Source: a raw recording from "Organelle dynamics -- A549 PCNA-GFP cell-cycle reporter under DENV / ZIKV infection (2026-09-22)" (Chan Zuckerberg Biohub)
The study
Live A549 human lung adenocarcinoma cells carrying endogenously tagged PCNA-GFP, a cell-cycle reporter that marks DNA replication foci in S phase, were left uninfected (well C2) or infected with dengue (C3) or Zika virus (C4) at MOI 5, with 70,000 cells seeded per well. They were imaged in 3D on a combined label-free and light-sheet microscope, 28 fields per condition.

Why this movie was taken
It is one dengue field from this collection, made to follow cells and their cell cycle during infection; it was not chosen for what it shows. Left: PCNA-GFP (white). Right: label-free phase of the same field, one plane. 91 frames, 30 min apart, from 3 to 48 h after infection; virus was added before filming. Scale 0.227 µm per pixel. No channel reports which cells are infected. Fluorescence is a projection that may not span the full cell depth, shown with gamma 0.55 and fixed contrast; the brightest parts can saturate. Bleaching, drift and focus are uncorrected. Fields of one well may overlap, so they are not independent replicates.

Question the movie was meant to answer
Do PCNA-GFP signal and pattern, cell division, cell shape and cell survival change over time in a dengue-exposed culture, and if so when and in which cells?

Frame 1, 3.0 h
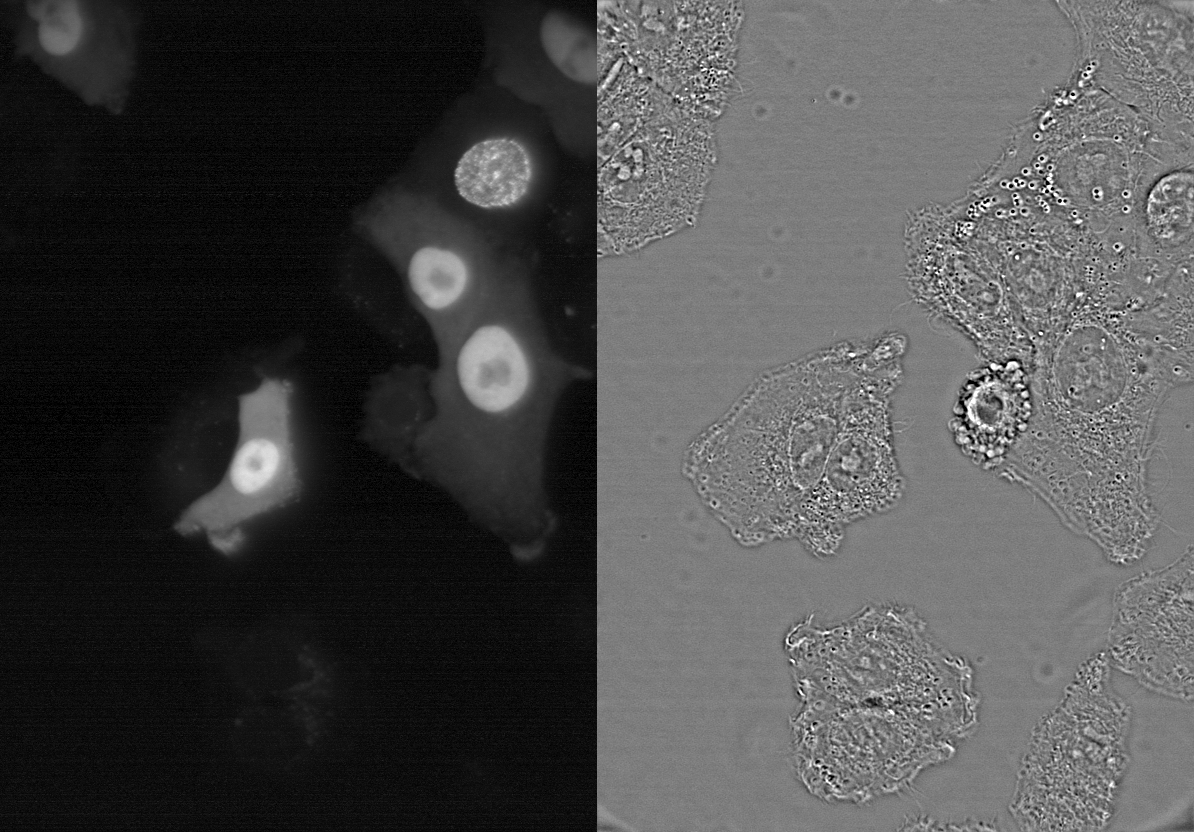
These A549 lung carcinoma cells carry PCNA, the ring-shaped clamp that holds DNA polymerase on its template, fused to GFP. In G1 and G2 most PCNA is diffuse in the nucleoplasm and spares the nucleoli; in S phase it loads at replication sites and forms foci whose pattern changes as early- and then late-replicating DNA is copied. Dengue enters by endocytosis and replicates on ER membranes, so any effect on the nuclear cycle would be indirect. The movie asks whether replication, division and survival change as infection proceeds.

At 3 h the culture is sparse, spread and out of synchrony. One nucleus in the upper cluster is in S phase, its PCNA gathered into many fine foci across the interior and along the rim, probably early to mid S. Its two neighbours, and the brighter isolated cell, hold smooth PCNA around dark nucleoli, so they are in G1 or G2, which one image cannot separate. Several cells plain in phase have almost no PCNA-GFP, so reporter level varies and their cycle stage is unreadable. One rounded, heavily blebbed cell beside the cluster looks to be dying; at 3 h this is probably too early for viral killing, and no marker shows who is infected.

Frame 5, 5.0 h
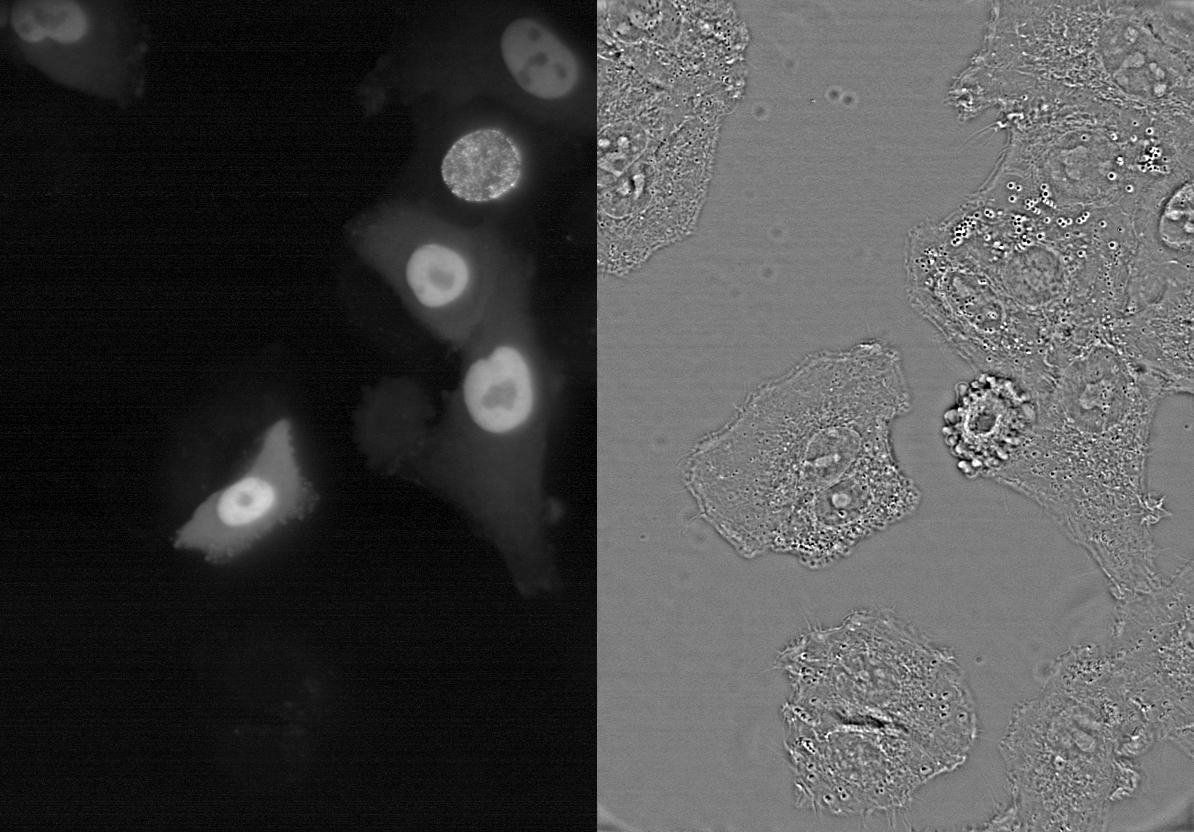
The cell in S phase is still copying its genome: PCNA foci persist at every time point, as expected of a phase that usually lasts many hours. By 5 h the interior foci look finer and bright spots line more of one side of the nuclear rim, where heterochromatin often lies. This may be progress toward mid S, though focus could contribute. Its two neighbours keep smooth PCNA around dark nucleoli, as does a fourth nucleus now more fully in view above, so none visibly enters S phase. The lower neighbour's nucleus becomes notched at 5 h, probably bent by cytoskeletal forces as the cell elongates.

The brightest PCNA cell retracts its upper arm while its edge ruffles. I called it isolated, but phase shows it shares an island with a PCNA-poor partner. The blebbed cell remains attached with coarser blebs and has not visibly burst, so death remains unproven. No cell divides, and nothing here separates infection from ordinary behaviour.

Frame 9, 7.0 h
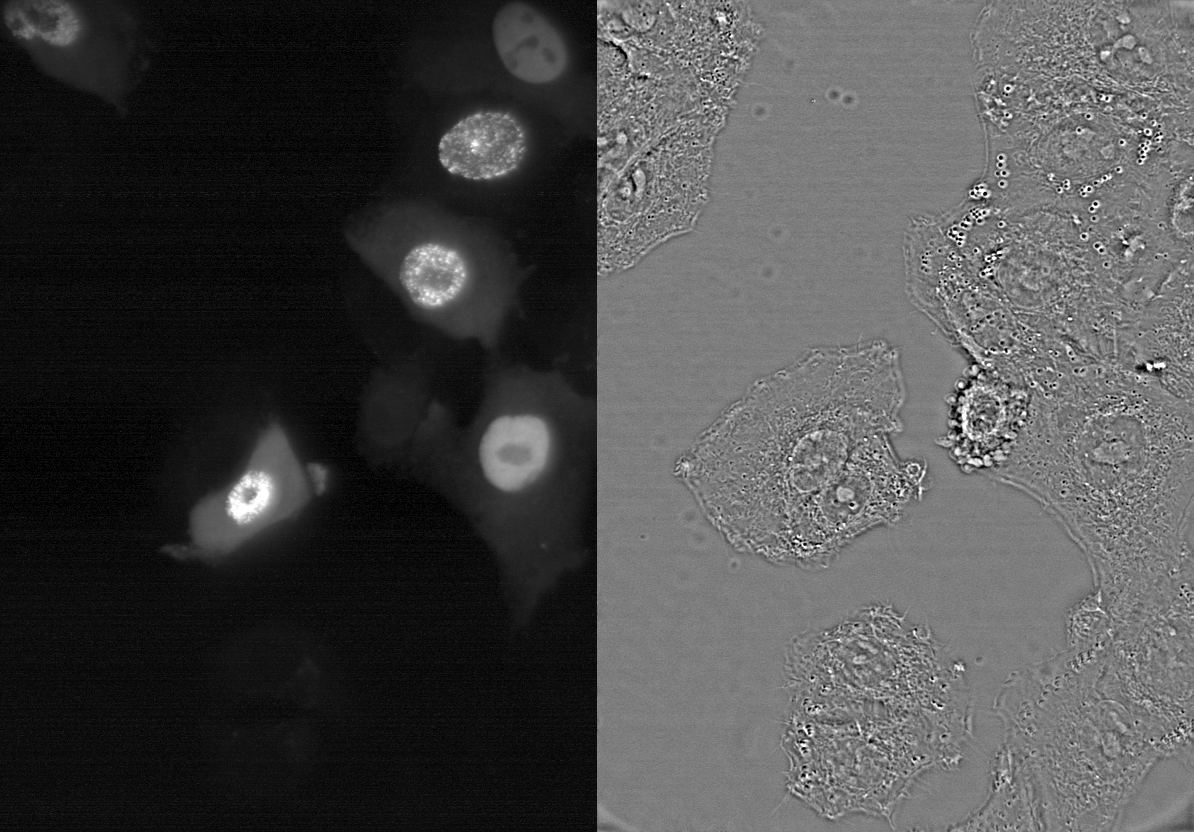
Three cells start copying their DNA in this interval, so dengue exposure has not blocked S-phase entry here, though whether these cells are infected is unknown. The brightest PCNA cell switches from smooth nuclear PCNA at 5.5 h to dense foci at 6.0 h. The cell at the upper left edge does so between 5 and 6 h, and the cell just below the original S-phase cell between 6.5 and 7 h. Each change takes about one time step, as expected when origins fire and clamp loaders move diffuse PCNA onto DNA. This shows they were in G1, settling the G1-or-G2 question for them. Their near-coincidence may be chance or partial synchrony from seeding.

The original S-phase cell keeps its rim foci and builds a brighter interior focus from 6 h, supporting progress toward mid or later S. The lower neighbour stays smooth; its nuclear notch relaxes as its upper arm retracts. The blebbed cell persists without bursting, and no cell divides.

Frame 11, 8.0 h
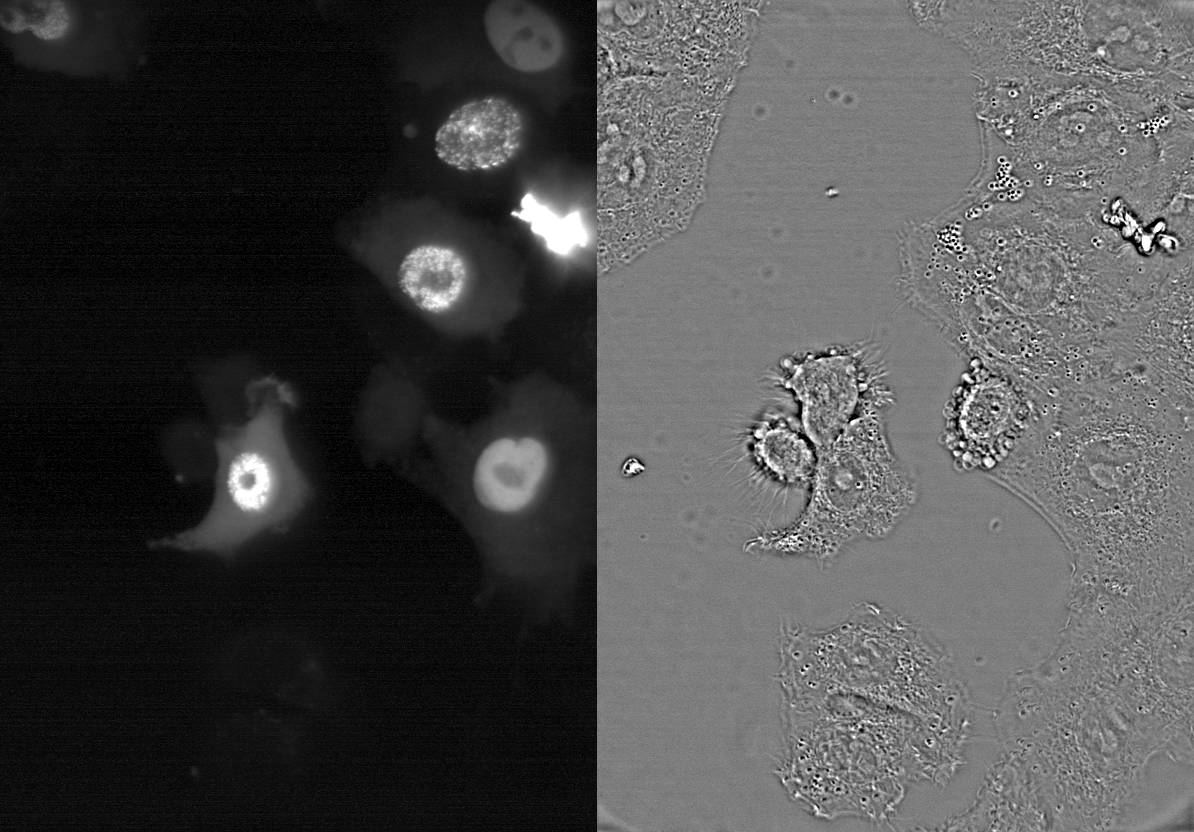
The PCNA-poor partner of the brightest cell goes through mitosis, the first division in this field. Still flat at 7.0 h, it pulls in by 7.5 h to a thick body anchored by retraction fibres. By 8.0 h two separate, blebbing cells stand in its place, as expected when actomyosin drives rounding and cytokinesis. Faint PCNA-GFP fills the rounded cell, consistent with nuclear envelope breakdown, and then marks both daughters dimly. The mother must have been in late G2 at 7.0 h, and dengue exposure has not blocked mitosis here, though its infection status is unknown.

Beside it, the brightest PCNA cell keeps replicating and sends a ruffled arm upward, probably into the vacated space. The original S-phase cell's interior focus dims, weakening my case for late S. The lower neighbour's nuclear notch returns, so it had not settled. The blebbed cell holds faint diffuse PCNA-GFP and shows a nucleus, suggesting its membrane is intact. The saturated object over the cluster is probably drifting debris, not PCNA.

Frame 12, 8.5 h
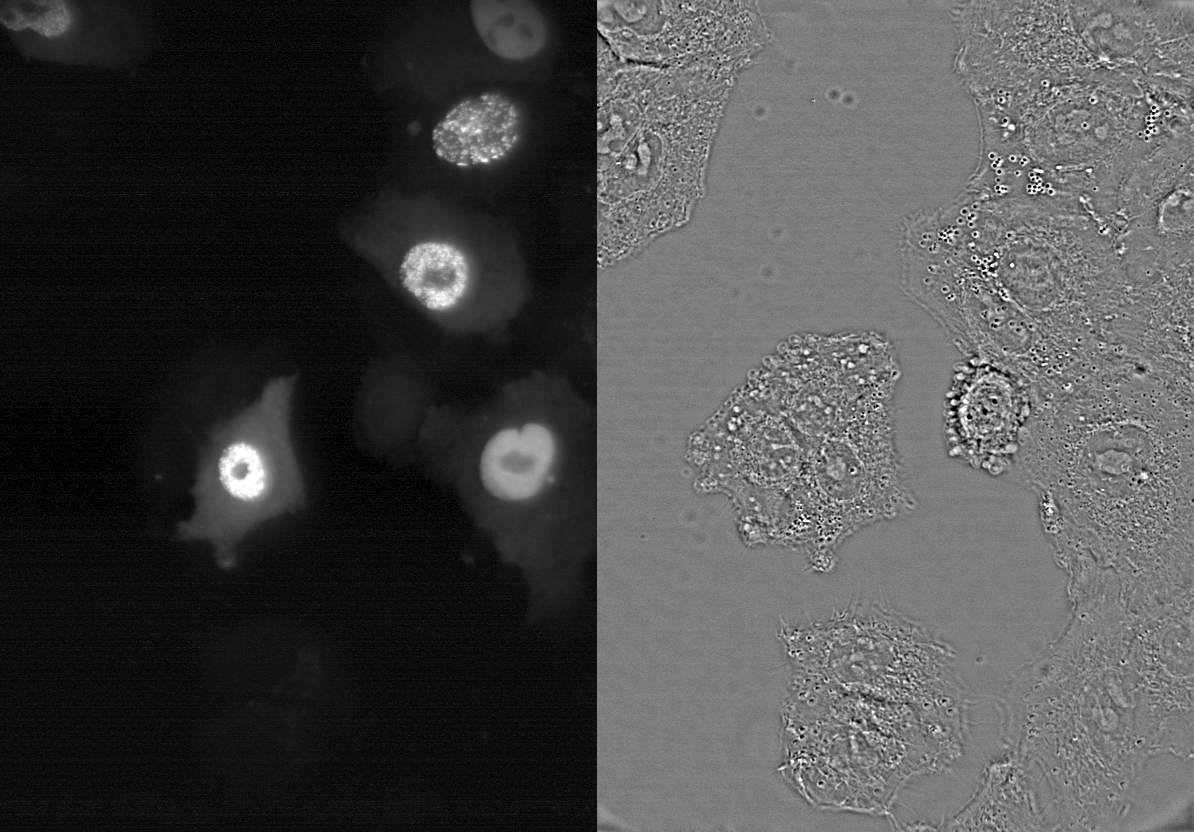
The two daughters complete mitotic exit by flattening back onto the substrate, within about 30 minutes of appearing as separate rounded cells. As cortical contractility falls after cytokinesis, integrin adhesions probably re-form along the retraction fibres that held the mother's footprint. The blebs and fibres have largely gone, and phase shows a flat three-cell island with interphase-like nuclei, so the division has yielded two daughters that both re-adhere. Their faint PCNA-GFP nearly vanishes, most simply because a thinner cell puts less diffuse protein in each pixel.

The brightest PCNA cell keeps replicating. Its ruffling arm tip smooths to a point and its lower trailing process shortens as the daughters refill the space beside it.

The original S-phase cell now has coarser, better separated foci, some bright along the lower rim. This revives the case for mid-to-late S, where replication clusters in heterochromatin. The lower neighbour's nuclear notch deepens while its PCNA stays smooth. The blebbed cell persists intact, and the saturated object has left, confirming loose debris.

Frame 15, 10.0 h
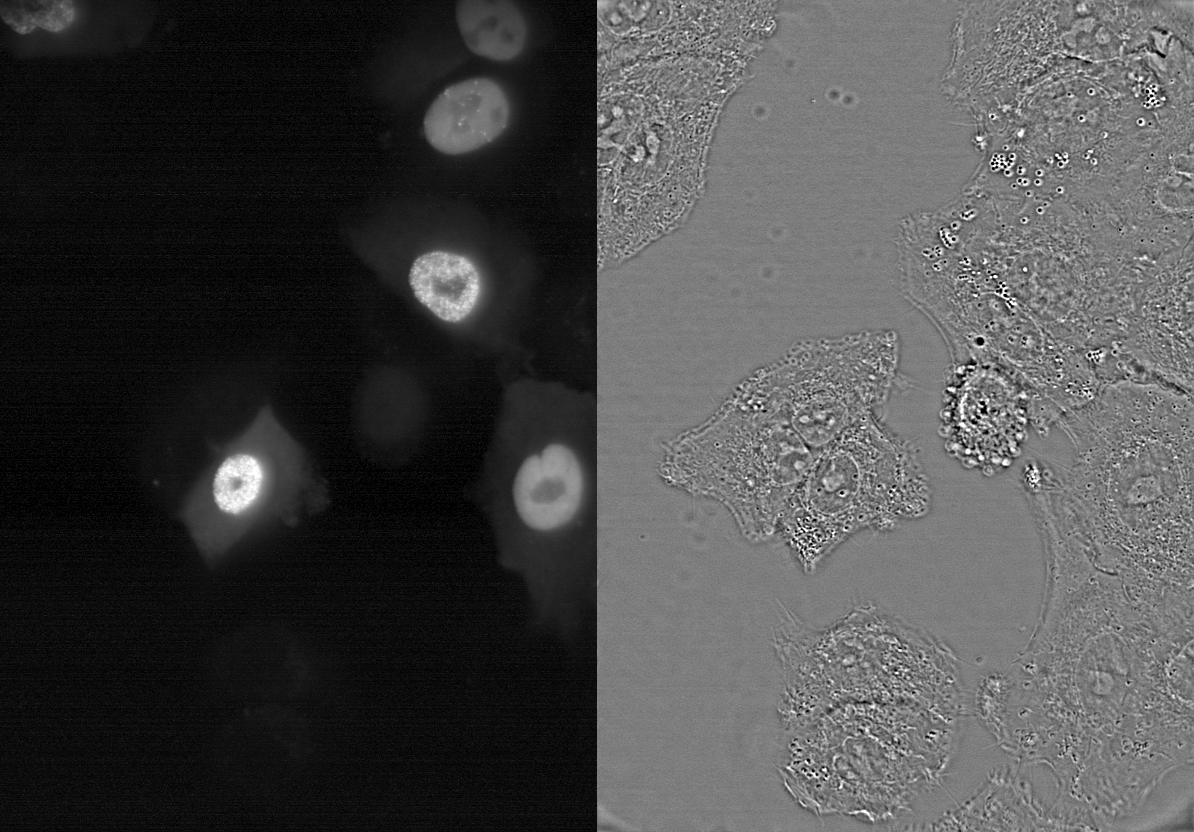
The original S-phase cell finishes copying its genome and enters G2. Through 9.0 and 9.5 h its PCNA gathers into fewer, larger foci against a darkening nucleoplasm, the late-S pattern of clustered heterochromatin replication. By 10.0 h PCNA fills the nucleus smoothly around dark nucleoli, with only a few spots left. Once the last forks finish, clamps are unloaded from DNA, so PCNA is released into the nucleoplasm, probably rather than destroyed. This settles the late-S question and shows that my doubt at 8 h was misplaced. S phase here lasted at least 6.5 h and completed despite dengue exposure, though infection of this cell is unknown.

The three later entrants still carry fine, dense foci, consistent with earlier S. The brightest cell throws out a side ruffle at 9.0 h that broadens into a protrusion as its upper arm shortens. The lower neighbour stays smooth and notched while its edge draws away from the blebbed cell, which remains intact.

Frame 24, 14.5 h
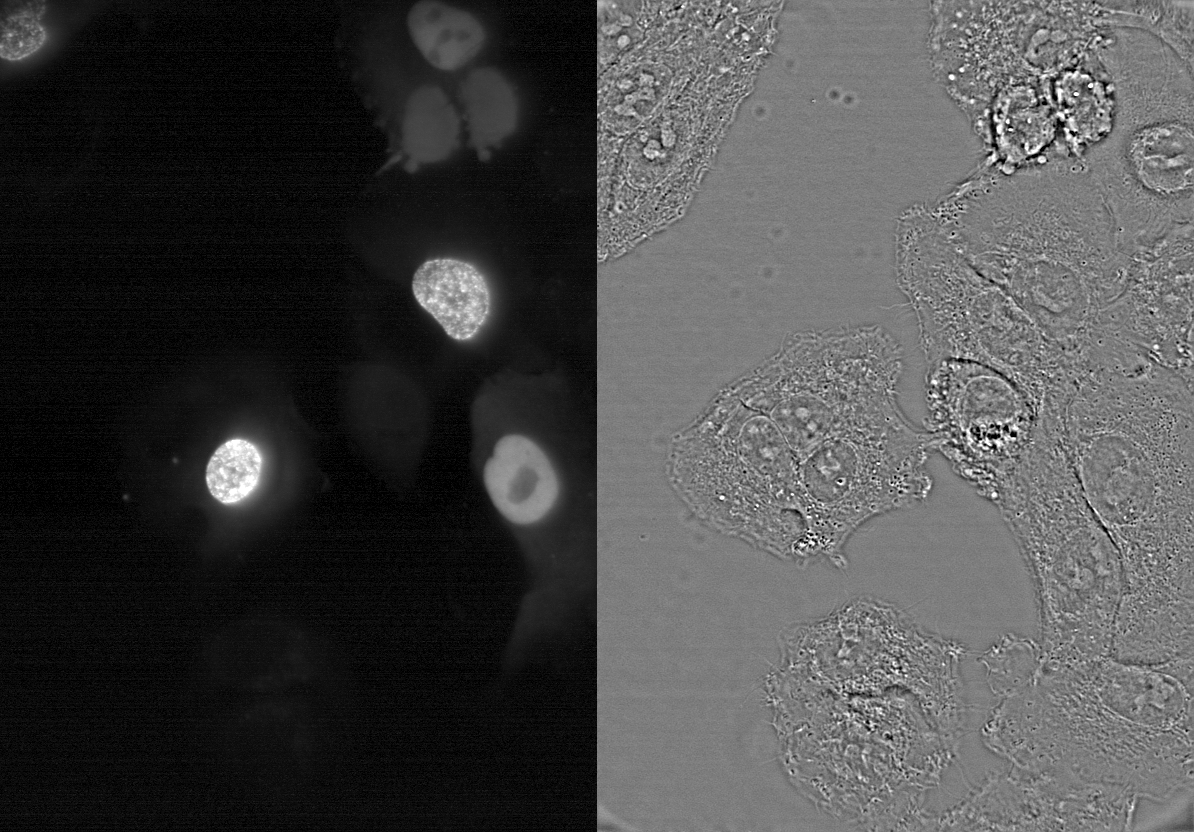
The original S-phase cell now finishes its cycle by dividing, so this cell, whatever its infection status, passed from replication through G2 and mitosis in a dengue-exposed culture. Its last PCNA spots are gone by 11.0 h, and the nucleus stays flat and smooth until 13.5 h. By 14.0 h the cell is round, with PCNA-GFP spread through the cell body and into its retraction fibres, showing that the nuclear envelope has broken down. By 14.5 h two blebbing daughters stand apart, so G2 took roughly 3 to 4 h. It is not alone: a PCNA-poor cell at the right edge of the cluster rounds at 12.5 h and is spreading again, blebbed, by 13.0 h, so it very probably divided too.

The brightest cell and the upper-cluster S-phase cell keep replicating, with coarser foci that now reach the once-dark interior, probably a move toward mid S. From 10.0 to 14.5 h both nuclei gain about a fifth more PCNA-GFP while their cytoplasmic haze falls by about 40 to 50%. The notched, non-replicating neighbour loses far less haze, so PCNA is probably being drawn into replicating nuclei, with thinning a smaller part.

The blebbed cell loses many blebs, elongates and touches the island, its faint PCNA-GFP spreading wider. It is probably re-spreading, so my early reading of dying now looks wrong.

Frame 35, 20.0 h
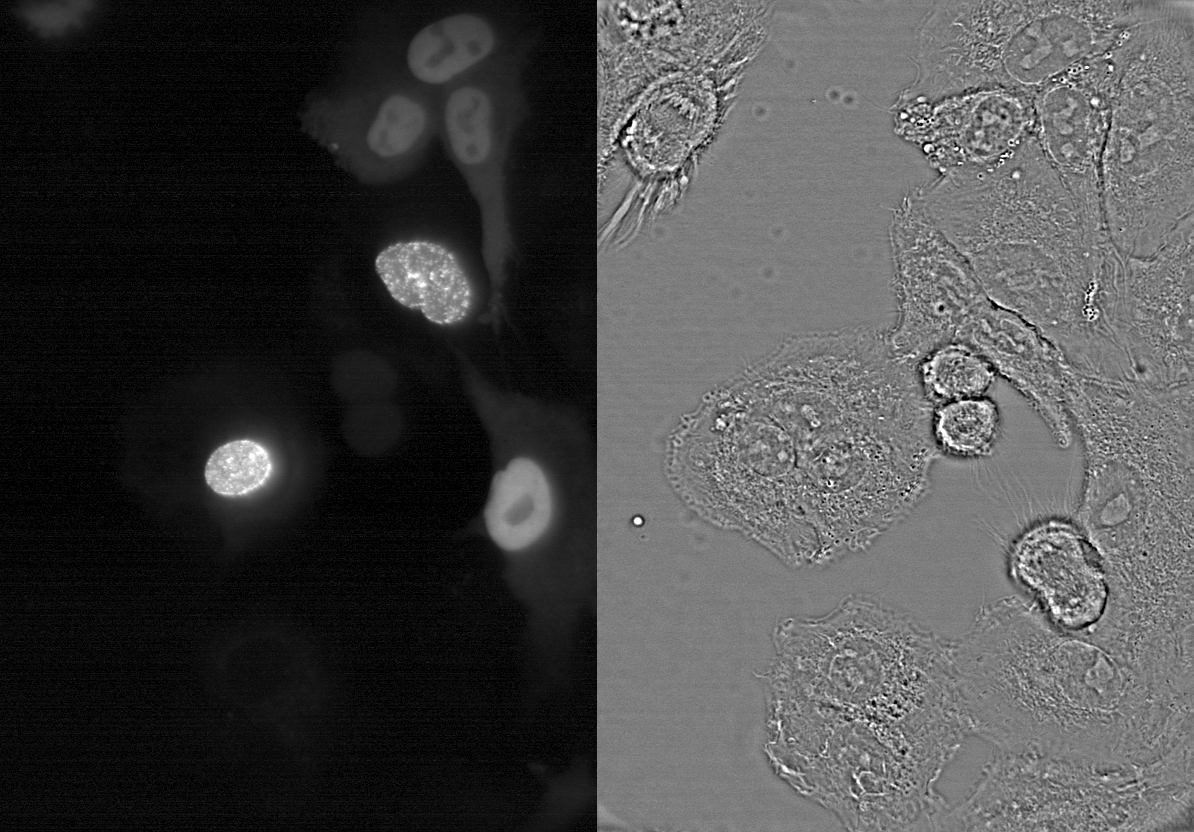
The culture goes on dividing through 20 h of dengue exposure, and the blebbed cell turns out to be viable. Still one body at 19.5 h, it is two compact daughters by 20.0 h, each with faint PCNA-GFP; this disproves my first reading of dying. A PCNA-poor cell just above it has already divided between 17.5 and 18.0 h. Below it, another has rounded into an indented body on retraction fibres, and one in the upper-left island shows two separated chromosome plates at 20.0 h, so it is in anaphase.

The upper-left PCNA cell completes S phase: its foci become few and large by 17.0 h and are gone by 18.0 h, about 12 h after they formed. At 19.5 h its nuclear signal gives way to dim, even PCNA-GFP in a rounded cell, and by 20.0 h the outline is blebbed, so it has probably entered and is leaving mitosis, though most of it lies outside the field.

The original S-phase cell's daughters re-import PCNA by 15.5–16.5 h and, without foci, are probably in G1. The upper-cluster cell, 13 h in, gains larger interior and rim foci. The brightest cell nearly loses its foci from 17.5 to 18.5 h and regains them by 19.5 h. Its rim and nucleolus stay sharp, so neither focus nor saturation explains this; clamps were probably released and reloaded. Drugs that stall forks cause such PCNA loss and recovery [PMC11765805], so a pause in replication is possible. The lower neighbour's 17 h without foci makes an ordinary G2 unlikely.

